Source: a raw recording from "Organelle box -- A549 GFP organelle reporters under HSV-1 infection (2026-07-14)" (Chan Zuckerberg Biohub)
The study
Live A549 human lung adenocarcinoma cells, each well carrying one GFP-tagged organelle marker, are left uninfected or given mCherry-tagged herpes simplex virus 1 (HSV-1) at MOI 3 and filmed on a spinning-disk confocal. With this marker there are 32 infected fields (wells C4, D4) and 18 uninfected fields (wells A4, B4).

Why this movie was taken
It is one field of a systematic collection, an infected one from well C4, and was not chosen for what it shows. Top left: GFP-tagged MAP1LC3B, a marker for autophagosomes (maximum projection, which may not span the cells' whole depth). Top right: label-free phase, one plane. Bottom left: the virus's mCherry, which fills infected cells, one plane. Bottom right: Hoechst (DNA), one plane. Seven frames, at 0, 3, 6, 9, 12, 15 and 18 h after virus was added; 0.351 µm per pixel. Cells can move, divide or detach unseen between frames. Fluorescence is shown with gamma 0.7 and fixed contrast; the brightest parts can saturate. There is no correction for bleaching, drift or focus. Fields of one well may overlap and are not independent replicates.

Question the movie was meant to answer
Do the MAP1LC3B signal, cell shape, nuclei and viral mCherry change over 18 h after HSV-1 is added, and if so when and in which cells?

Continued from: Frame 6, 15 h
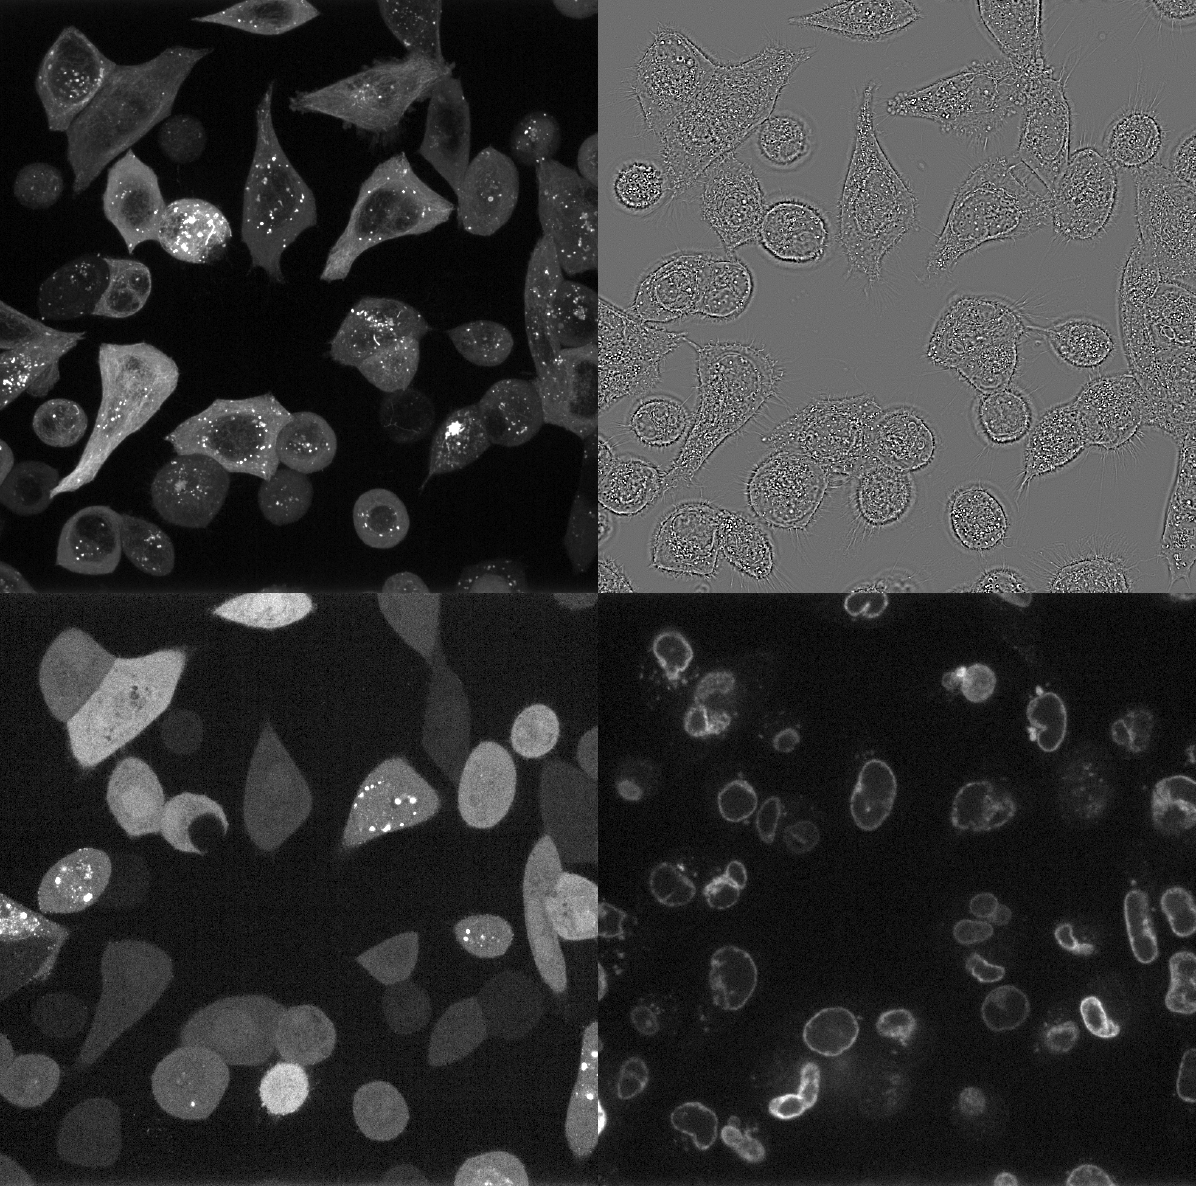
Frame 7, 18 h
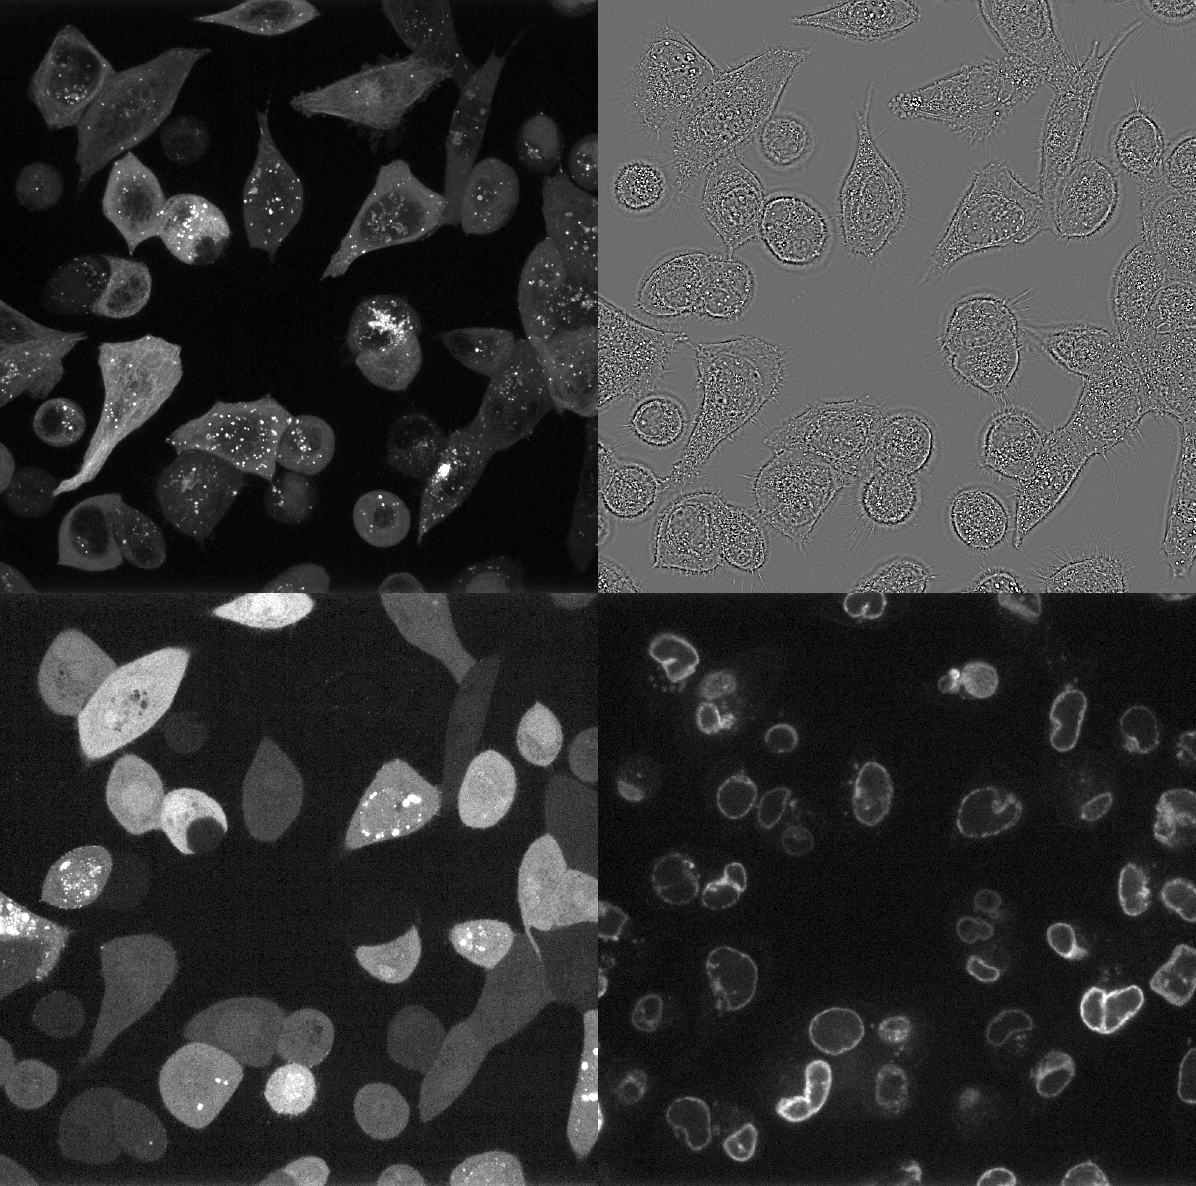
Infection is still deepening in attached cells, without visible widespread lysis. The LC3B-laden rounded cell and the small cell beside the multinucleate one gain mCherry. The right-hand member of the bottom-left pair becomes faintly positive as its nucleus develops a rim, again linking expression to probable chromatin displacement. The multinucleate cell remains mCherry-negative, but its nuclei now look more rimmed, weakening their use as an uninfected contrast.

That cell also rounds and gathers LC3B into a large perinuclear mass, suggesting stalled turnover or vesicle clustering, though rounding thickens the projection. In the positive cell right of the elongated central one, dimmer LC3B vesicles collect around the nucleus while mCherry spots enlarge, but the two mostly do not coincide, so the spots could be acidic lysosomes or aggregates.

The lower-right spindle cell and its neighbour re-spread, so infected cells retain adhesion machinery. The mCherry-poor, LC3B-poor body in the rounded cell still contains the neighbour's nucleus, so it is probably an overlapping or engulfed cell. Uninfected fields at 18 h are nearly closed, contain dividing cells and keep even nuclei with few bright LC3B puncta, so the retraction and overall LC3B change here probably stem from infection, although single-cell responses remain heterogeneous.

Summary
HSV-1 takes over A549 cells asynchronously, while LC3B reports the balance between autophagosome formation and clearance. At 0–3 h no cell makes detectable mCherry, and LC3B is mostly diffuse with scattered puncta. At 6 h about half a dozen cells become faintly positive, while cells across the sheet have already retracted. By 9 h more than twenty cells express mCherry, and by 12 h most do; expression generally deepens through 18 h. Onset spread over several hours is also known from other work at similar MOI (PMC5671993). Positive nuclei increasingly show a DNA rim around a dim interior, probably because viral replication compartments displace chromatin, as known from other work (PMC5378911).

LC3B follows no single course. Bright puncta rise overall from 6 h to 9–12 h, but some infected cells lose them as mCherry rises while others accumulate large bodies or perinuclear clusters. Of the bodies seen at 6 h, some disperse by 9 h, and one such cell probably clusters LC3B again by 15 h. Viral restraint of autophagy, faster clearance and stalled turnover may therefore dominate in different cells. Rounding is often reversible, and many cells remain attached at 18 h without visible widespread lysis.

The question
Viral mCherry clearly changes: it is absent at 0–3 h, faint at 6 h, common at 9 h and in most cells from 12 h. Nuclear remodelling tracks expression best, visible at 9 h and widespread at 15–18 h, although some rims precede detectable mCherry; strong rims are almost absent from three uninfected fields. Cells retract by 6 h, before most express mCherry: they cover about three quarters of the field at 0–3 h and about 40% at 18 h. Two other infected fields also retract, whereas uninfected cells spread to about 90% cover and continue to divide, so retraction probably belongs to infection even in cells without detectable mCherry. LC3B changes from 6 h in both positive and negative cells, in different directions. Bright puncta reach about 10 per 1,000 µm² of cell area (6–9 in the other infected fields) against one to three in uninfected fields, partly because cells shrink and thicken. Puncta cannot reveal flux, and well differences cannot be excluded.

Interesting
1. Several infected cells accumulate bright mCherry bodies mostly without matching LC3B puncta, from 9 h in a spindle-shaped cell near the left edge. In the cell right of the elongated central one they go from a single spot at 12 h to about thirty at 15 h and enlarge by 18 h, as its bright perinuclear LC3B cluster is lost between 12 and 15 h. Lysosomal delivery is plausible (moderate confidence), since mCherry resists acid quenching (PMC3931630); mCherry aggregates are an alternative. LysoTracker, LAMP1 staining and bafilomycin would distinguish them.

2. The spread cell near the top stays mCherry-negative at 18 h, with a bright, fairly even main nucleus and small DNA bodies already present at 0 h. It may have escaped infection, as about 5% would at a true MOI of 3, or it may block expression (low confidence on which). Staining for ICP4 and viral genomes would tell.

3. The mCherry-poor body in the LC3B-laden rounded cell is a dimmer neighbour with its own nucleus, followed beside that cell from 6 h and set into it by 15 h. Infected cells may overlap or engulf neighbours; the crescent cell beside the multinucleate one could be similar. Overlap is likelier than engulfment (low-to-moderate confidence). Membrane-labelled z-stacks taken every few minutes would test this.

